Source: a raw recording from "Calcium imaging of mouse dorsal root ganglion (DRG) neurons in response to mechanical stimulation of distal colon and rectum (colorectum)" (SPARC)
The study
The authors image whole DRGs ex vivo, still connected to the colorectum, and apply distension, mucosal shear and then chemicals to the colorectum to characterise its sensory neurons and map them in thoracolumbar and lumbosacral ganglia.

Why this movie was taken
It is one of many recordings across mice, ganglia and stimuli, not chosen for what it shows. It is the L5 DRG of a male mouse, 20.7 weeks, zymosan group. By file name the stimulus is mucosal shear (fluid flow along the colorectal lining; 20-30 ml/min in the record); onset times are not recorded. VGLUT2 sensory neurons express GCaMP6f (brighter when calcium rises); only a small share of a ganglion's neurons serve the colon. Widefield. Top: fluorescence, reduced in size. Bottom: same field, aligned, each spot's rise over baseline relative to its surroundings (black none, white 4%), lightly smoothed; it hides field-wide changes, and movement, focus shifts or debris can light it up. 175 frames, listed as 0-34.8 s, one in 12 of 2100, so brief events can be missed; the record's frame rate and pixel size do not fit this file. Scale unknown.

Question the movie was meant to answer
Do any neurons in this ganglion change calcium during colorectal mucosal shear, and if so which, when and where?

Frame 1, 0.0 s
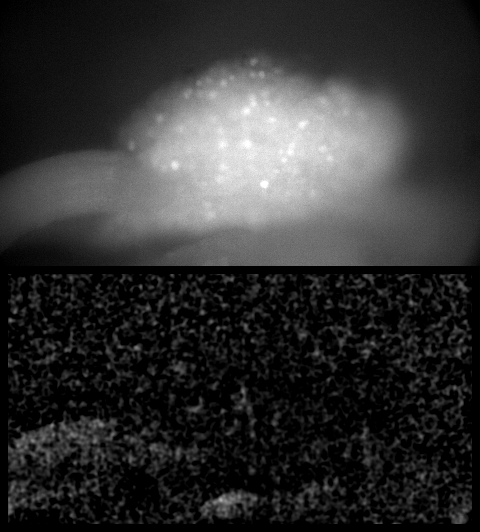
This L5 ganglion holds the cell bodies of sensory neurons, each with an axon that splits, one branch running to peripheral tissue and the other to the spinal cord. A colorectal afferent has its endings in the gut wall. If shear deforms the mucosa enough to open mechanically gated channels there, spikes travel up the axon and can invade the soma, where voltage-gated calcium channels open and GCaMP6f brightens within a fraction of a second, then fades more slowly. In other work, mouse colorectal afferents lie mainly in thoracolumbar and L6-S1 ganglia, so L5 probably contains few. Zymosan in the colon is known to sensitise such afferents, which might make weak shear more effective.

At this moment the neurons appear to be at rest. Dozens of somata stand out as round spots above the haze of deeper, out-of-focus cells, but their steady brightness reflects reporter level and resting calcium as much as activity, so the brightest cells are not necessarily firing. No soma-sized spot clearly rises above baseline. The faint, broad elevations lie over the attached nerve or root and along the lower tissue edge; axon bundles lack cell bodies, so slight movement or slow baseline drift is likelier than firing. Whether shear has begun is unknown.

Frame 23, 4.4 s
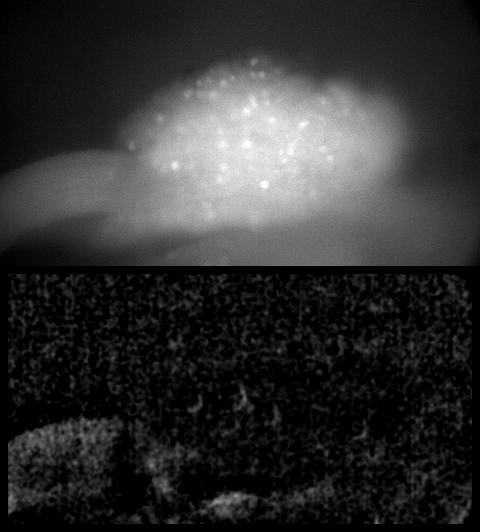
The ganglion's distinct somata look quiet: none rises and then decays as expected when a burst of spikes loads a cell body with calcium. The thin crescents in mid-ganglion barely change over 4.4 s and are probably not cells at all. They match dark specks fixed in the optical path, which mark the same positions when another ganglion is imaged.

One small site near the lower ganglion margin does behave like a brief calcium source. It appears by 0.8 s, peaks near 1.6 s and is almost gone by 2.4 s, then brightens again in the same place, more weakly, from 3.8 to 4.2 s. It is about three-quarters as wide as most somata. Drifting debris would not return to one spot, so a small or partly buried neuron firing short bursts is likelier.

The nerve or root stays broadly elevated, while a dark gap opens where it meets the ganglion and a diffuse patch grows beside it. These reshape together without outlining cells, which suggests shifting tissue or a drifting shadow, not recruitment of neurons. No shear response can be assigned yet.

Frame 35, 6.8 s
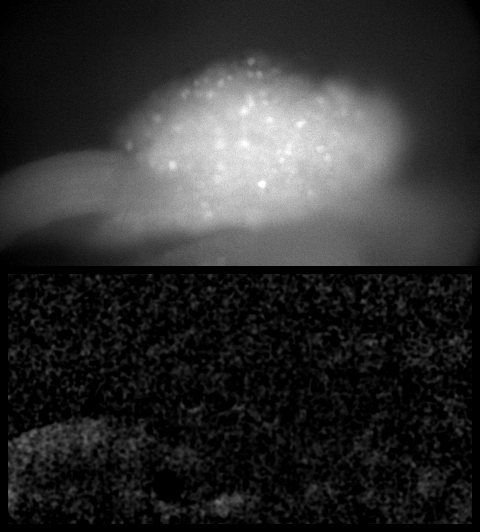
The small site in the lower ganglion brightens for the third time, which makes it the best candidate so far for an active neuron. It is faint at 5.2 s, peaks near 6.0 s at about 2% above its surroundings, dims by 6.4 s and is gone by 6.8 s. With peaks near 1.6, 4.0 and 6.0 s, it has brightened roughly every 2 s in one place. The tissue is still during this rise, so neither movement nor drifting debris explains it easily. Short spike bursts loading a small or buried cell body could, although no distinct soma is obvious there.

The whole ganglion also moves: its somata shift together by about a third of a cell width between 4.6 and 5.4 s. The mid-ganglion crescents weaken and change orientation with that step, as expected when tissue slides beneath specks fixed in the optics. The gap and patch beside the nerve peak at 4.8 s and collapse by 5.6 s, fitting a passing shift or shadow.

Other recordings of this ganglion, with shear or distension, also show a small step near 5 s, so the stimulus may be starting. The small site was active before then, which favours spontaneous firing.

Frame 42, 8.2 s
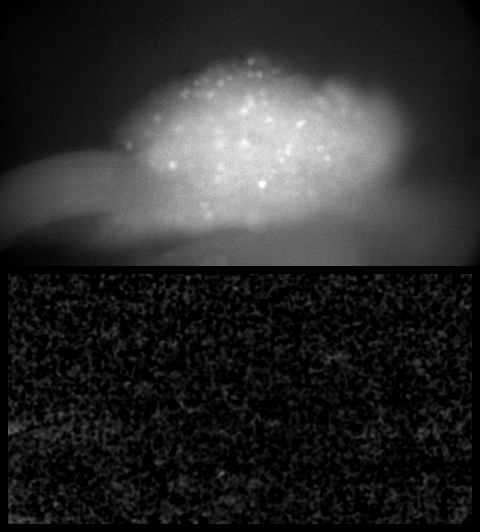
The small site in the lower ganglion brightens a fourth time, while the distinct somata stay quiet. It is faint at 8.0 s and clearer at 8.2 s, weaker than at 6.0 s but in the same place and again about 2 s after the previous peak. Chance bright patches or debris would not keep that position or spacing. Bursts in a small or partly buried soma fit better, and because they began so early, they look spontaneous rather than driven by shear.

The broad elevation over the nerve or root holds to about 7.8 s, then largely collapses by 8.2 s, together with part of the patch at the lower tissue edge. The whole field dims in the same step, by roughly 15% over cell-free background and 3-4% over the ganglion, while the somata do not move. Calcium leaving axons could not darken empty background. Less light or haze is therefore reaching the camera, perhaps because the fluid above the tissue has changed, and the nerve's elevation follows that light. A change in bath fluid could accompany shear, but it does not date its onset. The weak mid-ganglion crescents mark no cell.

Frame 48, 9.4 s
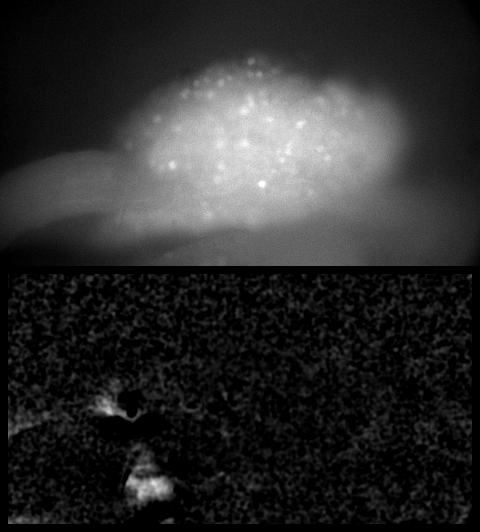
The ganglion's distinct somata show no convincing calcium response; the strong change here is probably mechanical, at the junction between nerve or root and ganglion. From 9.0 s, broad bright patches and dark gaps appear there together, strengthen by 9.2 s and persist at 9.4 s. A soma on that edge fades into blur while cells farther away stay sharp, and a thin dark line now crosses the tissue beside the lower patch. Firing would fill cell bodies, so local bending, a focus shift or something passing over the tissue explains this better. The same junction was disturbed near 4.8 s, which suggests a recurring tug or passing object. Movement of the colon or bath fluid could cause it, but it does not date shear onset.

The small lower-ganglion site dims to a weak glow by 8.6 s. This fourth rise was smaller than the one at 6.0 s, but its return to the same place still favours a buried cell over noise. The nerve's elevation does not recover: it stays far below its level before 8.0 s, as does the light over cell-free background, so the loss belongs to the field's light rather than to axonal calcium.

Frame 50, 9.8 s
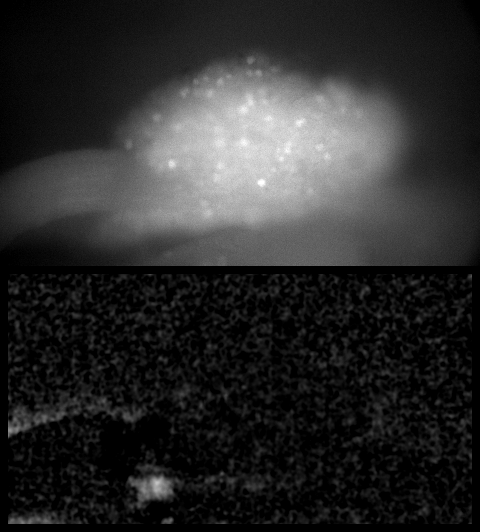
The ganglion is settling after the mechanical disturbance, and still no neuron shows a calcium response. The soma on the edge beside the nerve or root, blurred at 9.4 s, is distinct again by 9.8 s. Over the same interval its dark hole in the change map shrinks and closes without turning bright. The cell has therefore only regained its baseline appearance, which fits a return to focus or an obstruction clearing, not a spike burst loading it with calcium.

The bright patch next to that soma fades as the hole closes, and the thin dark line across the lower tissue is lost by 9.8 s. Somata across the ganglion also shift slightly together, supporting tissue movement, although something passing over the junction could have contributed. Recovery is incomplete: the lower patch shrinks but persists, and a weak band remains along the nerve's upper edge, probably because the tissue has not fully returned to its baseline position. None of this dates shear onset.

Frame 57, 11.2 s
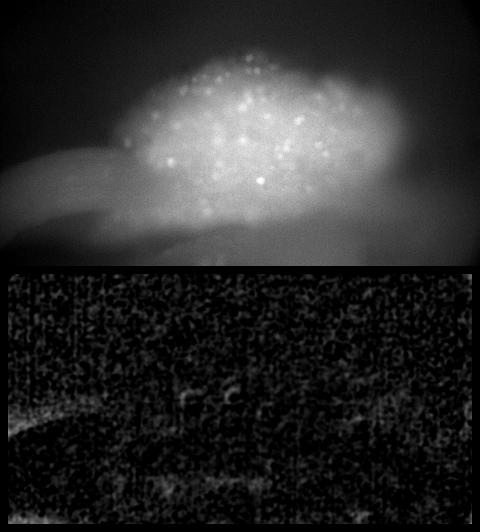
The ganglion's distinct somata still show no calcium response; the tissue is moving again, and the disturbance beside the nerve or root ends only after a second pulse. The gap there, still open at 9.8 s, closes by 10.0 s, reopens at 10.4 s and is gone by 10.8 s. The patch at the lower margin dims, brightens and collapses with it, leaving a weak band. Such rapid, coupled reversals suit a brief tug or passing object better than somatic calcium, which would decay within cell bodies. The small lower-ganglion site brightens weakly again from 10.2 to 10.6 s, about 2 s after its last peak, but the second pulse falls at the same moment, so this rise is less secure.

The two mid-ganglion crescents strengthen from 10.8 to 11.2 s as somata across the ganglion shift together by about a fifth of a cell width. The crescents mark where tissue has moved relative to specks fixed in the optics, so they report the pull, not a cell. Bath flow or colon movement could pull the tissue this way, but neither dates shear onset.

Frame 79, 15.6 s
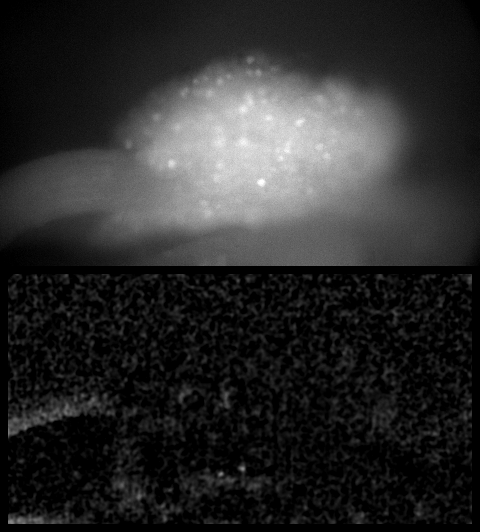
A small neuron in the lower ganglion is probably loading with calcium, in the clearest rise so far. The site lights up abruptly at 14.2 s, climbs to a peak near 15.0 s at about 5% above its surroundings, and has fallen by roughly half at 15.6 s. It holds its place, and the tissue has barely moved since 13 s, so this is a real local brightening rather than displacement. A train of spikes invading a soma would look like this. The source is slightly narrower than most somata and matches no distinct cell, so it is probably small or partly buried.

A second site lights up at 15.6 s, about three soma widths away. This is the same spot that brightened near 1.6, 4.0, 6.0 and 8.2 s, so it is a recurrent source, probably spontaneous, rather than a new responder.

The somata have shifted together, back opposite to their earlier direction, and the mid-ganglion crescents turn into thin vertical arcs, as specks fixed in the optics would when the tissue returns. Most of the ganglion stays quiet. The larger rise could be a sparse colonic neuron answering shear, but spontaneous firing or input from other tissue is equally possible without a known onset.

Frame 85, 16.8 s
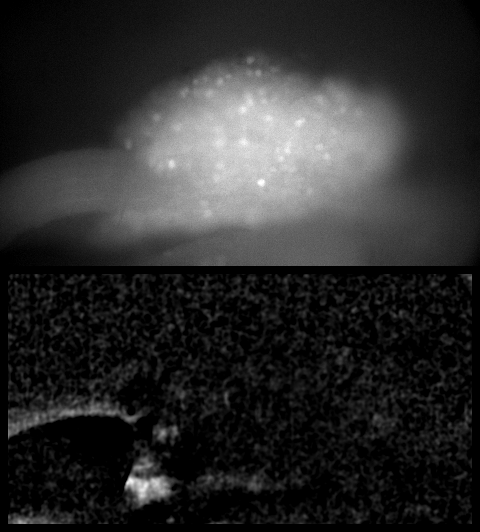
Both lower-ganglion sites fade in place, which strengthens the case for brief calcium transients. The larger one first brightens again, from 15.8 to 16.0 s, then dims at 16.2 s and is lost by 16.6 s, about 2.4 s after it appeared. Its two peaks, 0.8-1.0 s apart, suggest two spike bursts whose calcium pumps and buffers then cleared. The recurrent site stays bright from 15.6 to 16.0 s and has nearly gone by 16.4 s, so it ends first. Neither matches a distinct soma. The tissue shifts by less than a tenth of a cell width while they fade, which is unlikely to have ended both.

The junction with the nerve or root is then disturbed once more: a faint band forms there by 16.0 s, and a gap opens with a strong lower patch by 16.6 s, when the thin dark line is visible again. The patch beside a bright soma near the junction appears with it from 16.2 s, so it is probably displacement rather than firing. This recurrence fits repeated pulling or a passing object, and still does not date shear.

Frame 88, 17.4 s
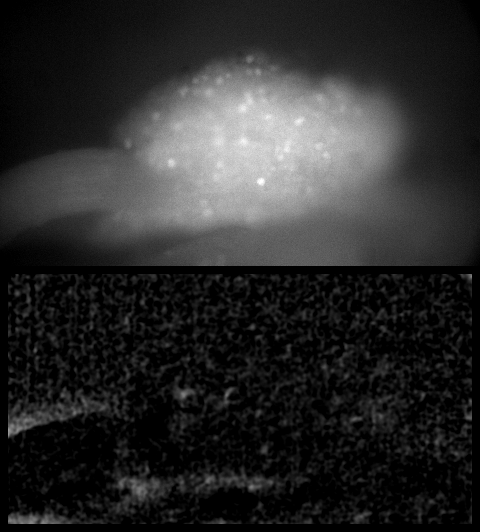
The ganglion is recovering from another mechanical disturbance, and still no distinct soma shows a clear calcium response. At the junction with the nerve or root, the patch beside the bright soma fades first, by 17.2 s. The strong lower patch weakens more slowly, then largely collapses between 17.2 and 17.4 s, as the dark hole at the edge soma closes without that cell turning bright. This again fits tissue relaxing or an obstruction leaving; calcium clearance would not reset several regions this way.

Farther into the ganglion, a compact patch strengthens from 17.0 to 17.2 s and holds to 17.4 s, while a nearby crescent bends into a curved arc. Both sit where the earlier crescents were, over specks fixed in the optics, and they strengthen as the somata step together by about an eighth of a cell width at 17.0 s. They therefore report tissue sliding beneath the specks rather than a cell loading with calcium. The two lower-ganglion sites do not reappear, and shear onset remains unknown.

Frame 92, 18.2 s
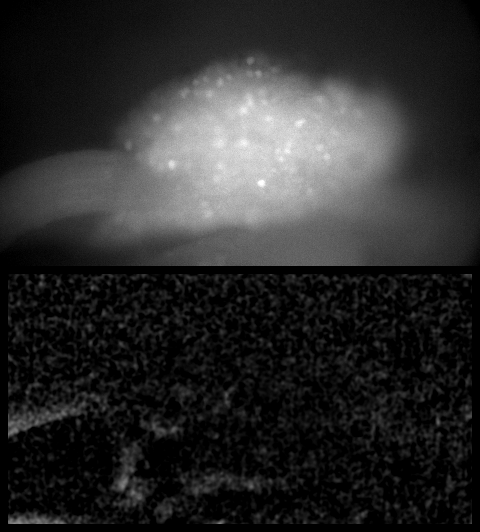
The ganglion's neurons show no convincing calcium response, and the mid-ganglion patch again behaves as a fixed speck, not a cell. It opens into an arc around a dark centre by 17.6-17.8 s, weakens at 18.0 s and is nearly lost by 18.2 s. The neighbouring arc fades with it as somata across the ganglion move together by about a fifth of a cell width, mostly in the last 0.2 s. Calcium should fill a cell body and decay on its own course, whereas marks in the optics appear and vanish together whenever the tissue shifts beneath them. A faint spot near the brightest soma lasts only until 17.8 s, too weak to call a response. Both lower-ganglion sites remain quiet.

The junction with the nerve or root has not settled: a diffuse patch returns beside its bright soma from 17.6 s, and an elongated band sharpens abruptly at 18.2 s. Neither outlines a cell, so another tug, or something passing over the tissue, is likelier than firing.

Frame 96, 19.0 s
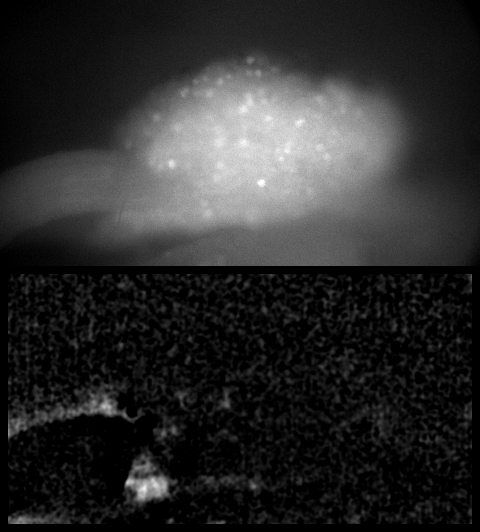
Another mechanical disturbance has built at the junction with the nerve or root, and still no neuron shows a convincing calcium response. The small shift at 18.4 s becomes a large one by 18.6 s: the nerve's bright band reaches the ganglion, a dark gap opens and the lower patch brightens with a sharp, straight edge. This pattern largely holds to 19.0 s. The soma on that edge is dimmer than at 18.2 s and lies in the gap, so a focus change or something covering it is likelier than firing.

A thin dark line beside the lower patch is visible again at 19.0 s, much as at 9.4 and 16.6 s. Its return to the same place makes free-floating debris less likely and favours a recurring fold, film or tethered fibre, perhaps moved by flow or the colon.

Farther in, a weak ring and a small patch lie over the fixed specks in the optics and mark no cell. The somata themselves hold position from 18.2 to 18.8 s, so the disturbance is local. Shear onset remains unknown.

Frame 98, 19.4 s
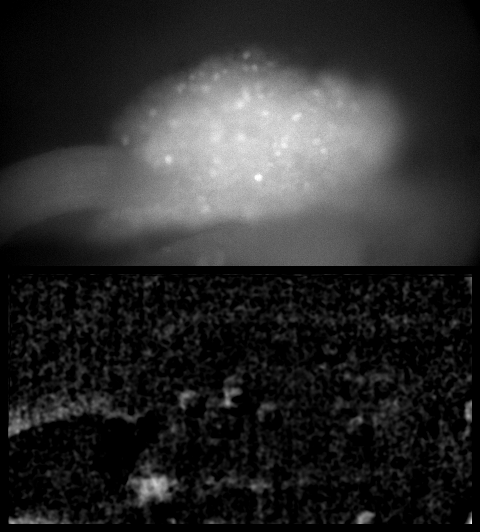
The whole ganglion is being pulled by its largest movement so far, and still no neuron shows a convincing calcium response. Its somata barely move until 19.2 s, then jump together by about two-thirds of a soma width by 19.4 s, carrying the nerve or root the same way. Several mid-ganglion marks in the aligned map gain a bright edge on the side toward which the tissue moved, and the clearest have a dark area opposite. They are specks fixed in the optics, over which the tissue has slid, and this is why they all share one orientation. Spikes should fill individual somata, and none of the visible cell bodies brightens at the jump.

The junction disturbance relaxes with this jump: the lower patch shrinks, the thin dark line weakens, and the edge soma becomes distinct as its dark hole disappears into a persisting gap. This supports a fold, film or fibre coupled to tissue movement over an independent floating object. Colon movement or bath flow could pull the ganglion, but shear onset remains unknown, and strong motion could mask a small response.

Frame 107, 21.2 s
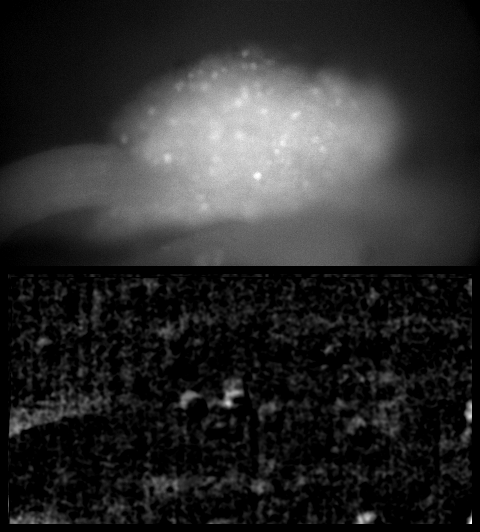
The ganglion's junction settles after the large pull, but the tissue as a whole stays displaced, and still no neuron shows a convincing calcium response. At the junction with the nerve or root, the gap is nearly closed by 19.6 s and the lower patch largely fades by 20.0 s. A weak patch returns from about 20.4 s, but the gap does not reopen, so no full disturbance follows. The nerve's outer band persists, probably from residual displacement.

The somata do not drift back. They snap briefly toward rest at 20.6 s and then move farther the other way by 21.2 s, each time by about a quarter of a cell width. Whatever pulls the ganglion is therefore still acting. The mid-ganglion marks persist with the same bright edges because the tissue remains offset beneath specks fixed in the optics.

A faint compact spot outside the ganglion, where no neurons are expected, holds from 20.6 to 21.2 s. It also lies over a fixed speck, so it says nothing against the lower-ganglion sites, which brighten and fade while the tissue is still.

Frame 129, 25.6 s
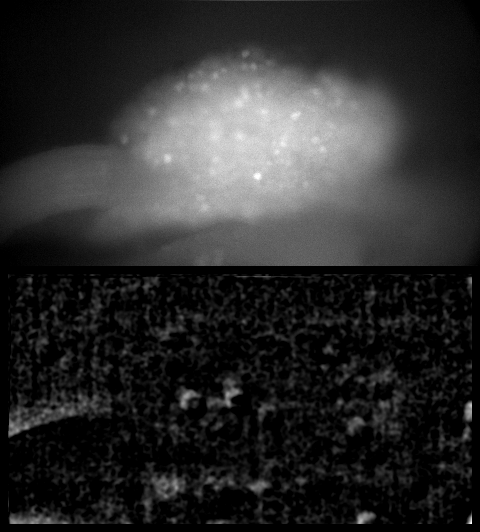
The ganglion is held in a displaced position, and its neurons still show no calcium response. Its somata move farther until 22.0 s, when they lie more than a full soma width from where they were before the pull, then drift part of the way back by 25.6 s with small irregular steps. No jump like that at 19.4 s occurs, so a transient as large as the 14.2-16.4 s one in the lower ganglion should have been seen if its source stayed in focus. None appears, and the recurrent lower site is also silent. Either shear is not being applied now, or it does not detectably drive the neurons in focus. A weak, brief or deeply buried response could still be missed, particularly in tissue this far displaced.

The mid-ganglion marks keep their places and roughly their strength because the offset persists; they are specks in the optics, not sustained firing. The nerve's steady band and the diffuse patches in the lower ganglion probably share that offset. With no new disturbance at the junction, a steady load such as continuing flow or altered fluid level seems likelier than brief tugs, but this movie does not show its source.

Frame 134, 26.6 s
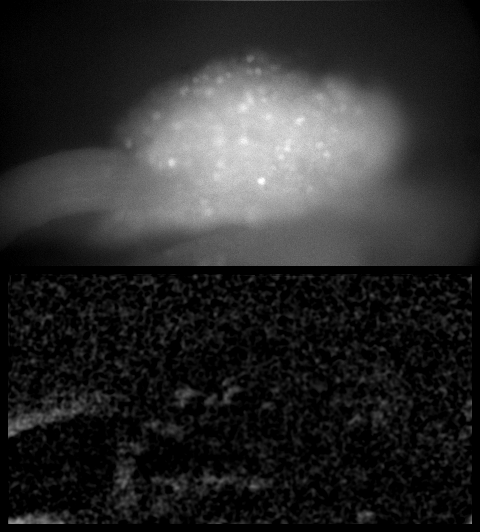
The displaced ganglion returns abruptly, and still no neuron shows a calcium response. Its somata begin to move by 26.4 s, then jump together by about two-thirds of a soma width by 26.6 s, reversing the pull of 19.4 s and carrying the nerve or root with them. A load on the tissue has probably been released.

The mid-ganglion marks fade sharply within the same 0.2 s after holding nearly steady until then. Clearance of calcium after firing would follow each cell's own time course. Specks fixed in the optics should instead fade from the aligned map at once when tissue returns to its usual place beneath them, as happens here. The diffuse patches in the lower ganglion and a small patch at the lower tissue edge weaken too; that patch also lies over a fixed speck.

At the junction with the nerve or root, a diffuse patch is faint at 26.4 s and clearer at 26.6 s without outlining a cell, perhaps the start of another disturbance. Colon movement or bath flow could have held and released the ganglion, but shear onset remains unknown.

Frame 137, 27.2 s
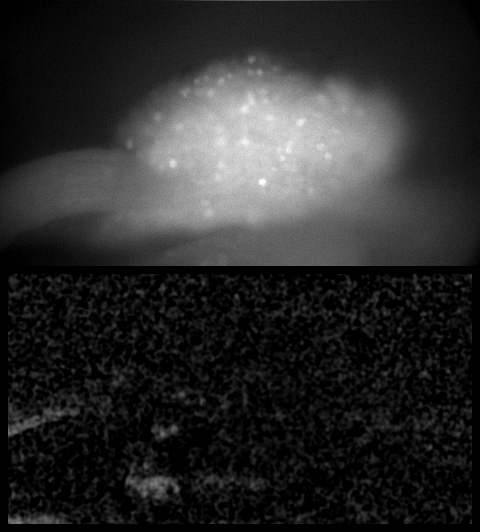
The ganglion enters another mechanical disturbance at its junction with the nerve or root, and still no neuron shows a convincing calcium response. The diffuse patch I suspected might start one at 26.6 s instead fades through 27.0 s. By 27.2 s a stronger lower patch with a sharp edge has replaced it, while the nerve's band narrows. Such an abrupt rearrangement across tissue without obvious somata suits a tug, fold or overlying film better than firing.

A patch beside the bright soma near the junction begins to sharpen at 27.0 s and is clear at 27.2 s. A calcium rise in that cell is possible, but the patch sits to one side and a patch also appeared there with the 16.6 s disturbance, so displacement is likelier. The edge soma stays distinct, so this is milder than at 19.0 s so far.

The mid-ganglion marks have nearly gone as the somata creep back, by about a fifth of a cell width, toward their position before the pull, which leaves little offset beneath the fixed specks. Both lower-ganglion sites stay dark. Shear onset remains unknown.

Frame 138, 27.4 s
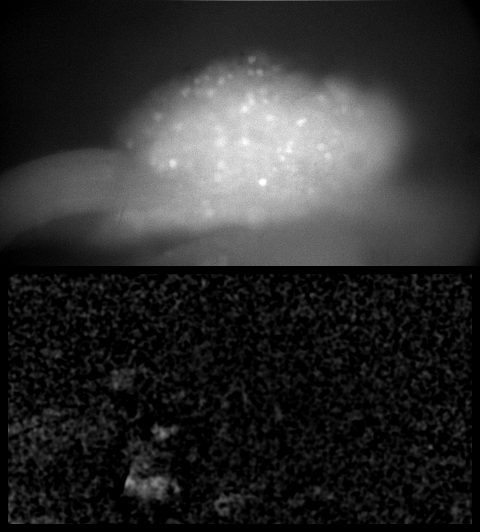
The mechanical disturbance at the junction with the nerve or root has now developed fully, and still no neuron shows a convincing calcium response. Within 0.2 s the edge soma dims and blurs, a dark hole opens over it in the change map, and the thin dark line returns beside the lower patch, as at 19.0 s. My earlier reading that this episode was milder no longer holds. Somata elsewhere keep their positions and most stay sharp, so this is local rather than a pull on the whole ganglion. A recurring fold, film or tethered fibre bending or covering the edge would explain it.

The whole field also brightens in this step, by about 20% over cell-free background and 4% over the ganglion, beginning to reverse the dimming of 8.2-9.8 s. The diffuse glow that replaces the nerve's outer band probably reflects this extra light or haze, because axonal calcium could not brighten empty background. A broad patch on the ganglion margin beside the edge soma outlines no cell either.

The patch beside the bright soma near the junction persists but does not fill that cell, again favouring displacement. The change in light may mean that the fluid above the tissue is changing, but shear onset remains unknown.

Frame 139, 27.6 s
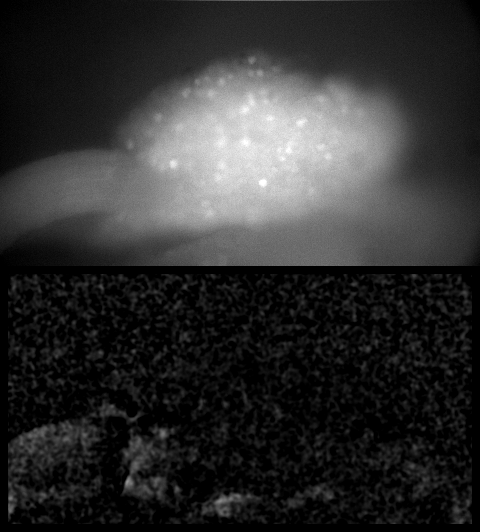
The ganglion's junction with the nerve or root eases within 0.2 s while the light over the whole field keeps rising, and still no neuron shows a convincing calcium response. The edge soma becomes more distinct, the thin dark line fades, and the margin patch and strong lower patch weaken. A dark hole remains over that soma and the gap stays open, so recovery is partial.

The nerve's elevation returns across its width, ending sharply at its outer border, and a patch strengthens along the tissue edge below the ganglion. Both rise with the cell-free background, which brightens by a further 12% or so, and both were reduced when the field dimmed near 8.2 s. They therefore follow the light or haze reaching the camera, not strain spreading through the tissue. Axon activity could in principle raise calcium in the nerve, but it would not brighten soma-free tissue and empty background at once.

The patch beside the bright soma near the junction weakens along with the lower patch, further supporting displacement. Somata elsewhere shift together only slightly, so the disturbance remains mainly local. Shear onset is still unknown.

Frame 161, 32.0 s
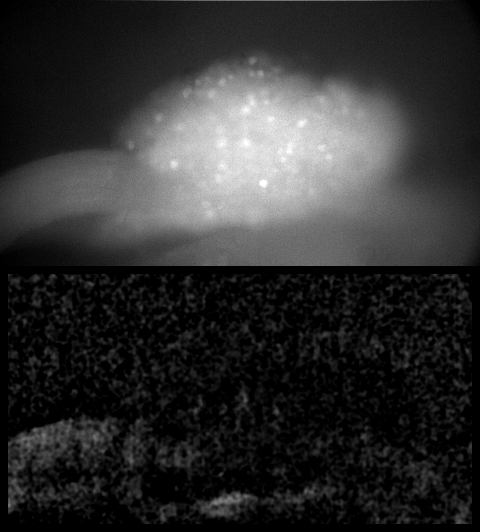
The ganglion returns to mechanical quiet after one more pulse at its junction with the nerve or root. At 27.8-28.0 s the edge soma blurs again, the gap and dark hole deepen and the sharp-edged lower patch strengthens. By 28.4 s all have cleared without that cell brightening, and no disturbance follows through 32.0 s. The field's light is back near its starting level by 27.8 s, and the elevations over the nerve and lower tissue edge persist with it, so they probably reflect that light rather than calcium.

The distinct somata show no calcium response, although a clear one lasting a couple of seconds should have been detectable in this calm. The recurrent lower-ganglion site brightens weakly again from about 30.6 s and is still raised at 32.0 s, by less than 2% above its surroundings. This rise is slower than its earlier ones, and the tissue is creeping slightly, so it is less secure. If real, it continues the activity seen since the first seconds, before any likely stimulus.

Faint thin arcs reappear in mid-ganglion as the somata drift together by a small fraction of a cell width. They are fixed specks in the optics rather than cells.

